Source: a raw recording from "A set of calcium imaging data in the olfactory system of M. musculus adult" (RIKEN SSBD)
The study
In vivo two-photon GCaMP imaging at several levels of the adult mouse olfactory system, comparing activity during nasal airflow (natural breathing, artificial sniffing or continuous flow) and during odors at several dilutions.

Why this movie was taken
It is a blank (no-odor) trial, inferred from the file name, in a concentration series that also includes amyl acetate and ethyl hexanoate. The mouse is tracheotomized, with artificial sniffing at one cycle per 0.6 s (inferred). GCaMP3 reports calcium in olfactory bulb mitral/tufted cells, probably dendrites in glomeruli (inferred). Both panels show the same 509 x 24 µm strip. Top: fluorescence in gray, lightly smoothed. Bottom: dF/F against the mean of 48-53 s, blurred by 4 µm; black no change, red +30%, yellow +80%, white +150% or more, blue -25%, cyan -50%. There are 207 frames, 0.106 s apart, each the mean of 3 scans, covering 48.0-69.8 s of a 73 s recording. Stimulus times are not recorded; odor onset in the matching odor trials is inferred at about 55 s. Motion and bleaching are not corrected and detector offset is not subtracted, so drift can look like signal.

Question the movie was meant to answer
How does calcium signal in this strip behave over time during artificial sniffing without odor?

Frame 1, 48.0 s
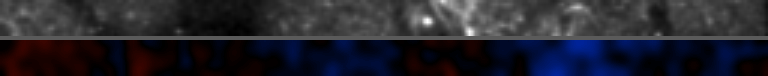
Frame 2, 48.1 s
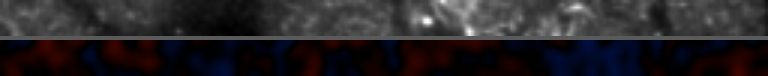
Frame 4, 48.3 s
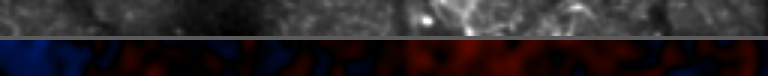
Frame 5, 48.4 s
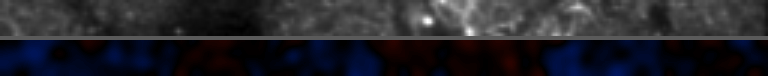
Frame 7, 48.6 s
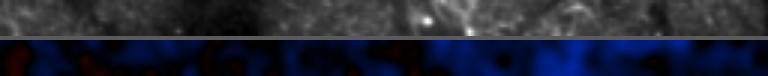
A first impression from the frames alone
Pump-period rhythm reverses sign across one tissue border. Notes 5, 8 and 10 measured the far end peaking as the curved process troughs (51.8-52.2, 62.9-63.6, 69.2-69.8 s). The sheets show a sharp edge between the far end and its neighbour at 49.2, 50.4, 59.7 and 62.9 s. A smooth tilt of the tissue would be expected to change gradually with distance. From other work, glomeruli and mitral and tufted cells can prefer different sniff phases. Inference: opposite phase could come from delayed or exhalation-linked receptor input, from inhibition during the neighbours' excitation, or from structures at different depths responding oppositely to the same axial movement.

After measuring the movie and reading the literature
Neighboring smell patches pulse in opposite time
With no odor present, one patch of a mouse's olfactory bulb brightens in each artificial sniff as the patch next to it dims, in the same way in five of five recordings of this one place; differently timed nerve activity in the two patches is more likely than tissue movement, but the test that would settle it was not done.

First, what could not be done. No movie has the pump stopped, its rate changed or a calcium-insensitive channel, so movement cannot be fully excluded. One test also came out partly against calcium: the left patch keeps a spatial pattern at pump frequency that uniform brightening and sideways shift do not explain (2.3% against 0.9% off-frequency). Unequal dendrites or axial movement could both give it.

What is seen is secure. The strip pulses every 0.598 s, and its left patch pulses the other way. It swings 7.1% and its neighbor across a dim gap 6.2%, 194° apart (interval 186-202°). The two opposed each other in 75 of 75 cycles: 35 in the blank and 10 before odor in each of four other trials. This is one mouse and one pair of patches. Phase is flat within each patch. Windows straddling the border differ by 159-174° in five of five movies, against at most 63° beyond it. The fourth patch is about 150° from the left patch, so the strip is not strictly two-phased.

The best evidence for calcium is one odor trial. Amyl acetate 1:900 excited the left patch and moved its phase from 188° to 60-80°. Near 61 s its rhythm was only 2.1-2.2% at 88-89% brightness, and then it recovered. None of 180 overlapping windows outside that response was as low. In the same trial the curved-process field lost its rhythm (10.1% to 0.7%) while the neighbor kept 6.5%. In the other three odor trials the left patch was not clearly excited and stayed within about 50° of antiphase. A constant mechanical part plus an odor signal is therefore not excluded. I put mainly calcium at 82%.

Could processing make it? The movie averages three scans, smooths lightly and blurs dF/F by 4 µm. Sampling is 5.6 frames per cycle. Averaging and blur soften waveform and border but cannot reverse one patch; the grayscale shows the reversal without the dF/F baseline. The strip is a 24 µm sliver that cuts the left patch at its edge, so its true shape is unknown.

Cause is untested. Late excitation and inhalation-timed suppression look alike at this frame rate. That the patches are glomeruli is inferred.

The nearest paper I opened, PMC6597857, shows clean air exciting some tufted cells and suppressing others. PMC8059884 shows inhalation lowering glutamate in a glomerulus. What is left is one stable half-cycle neighbor pair. The probable source, Iwata et al. 2017, was not readable; from memory it reports glomerulus-specific airflow oscillations and odor phase shifts, so I score this as an example, not a discovery.

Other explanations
(a) Axial pulsation with opposite depth gradients in two structures, alone or as the main part in L (about 14%). For: same frequency; leftover spatial pattern at pump frequency; whole-strip vertical displacement of 0.10 px (0.07 µm) at pump frequency; axial motion cannot be measured here. Against: near loss of the rhythm in C and its phase move and near-cancellation in L with the patches still visible; but the C result bounds motion in C, not in L. (b) Lateral motion (under 1%): no gradient term; 98% of L pixels share one sign. (c) Blood-flow absorption (about 2%): not directly tested. (d) Display, averaging or baseline artefact (under 1%): seen in grayscale without the dF/F baseline; see full report. Within the calcium reading, delayed or exhalation-linked excitation vs inhalation-timed suppression (including inhibition from neighbors) is about even; waveform nearly sinusoidal; L lags R and G4 by about 140° when odor excites it, in one trial.

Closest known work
Nearest opened: PMC6597857 (passages): artificial inhalation, GCaMP6f; clean air excites some superficial tufted cells and phasically suppresses others (21 of 231 superficial tufted, 2 of 89 mitral). Same: opposite polarity to clean air. Differs: single cells, 0.25 Hz inhalation. Left as new: an adjacent pair of patches stably half a cycle apart at 1.67 Hz. PMC8059884 (passages): inhalation sometimes lowers glutamate in a glomerulus, likely due to clean air; glomerular scale, no antiphase neighbor pair in passages read. PMC7378796 (passages): sniff-locked calcium in receptor terminals and mitral/tufted cells, receptor-neuron locking described as variable. PMC13116878 (abstract opening only): glomerulus-specific basal activity partly airflow-driven; phase not mentioned in the part seen. Iwata et al. 2017 (no PMC id, not opened): probable source, recalled as the same phenomenon.

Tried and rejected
Smooth phase gradient: rejected by window scan in 5 of 5 movies. Lateral motion: rejected by gradient regression. Per-cycle amplitude covariation: uninformative (L with C r=-0.38, L with N -0.31, N with C 0.24, 35 cycles). Waveform skew to tell excitation from suppression: inconclusive. Leftover spatial pattern as an axial-motion test: positive but not specific, counted against. First script failed on a missing module.

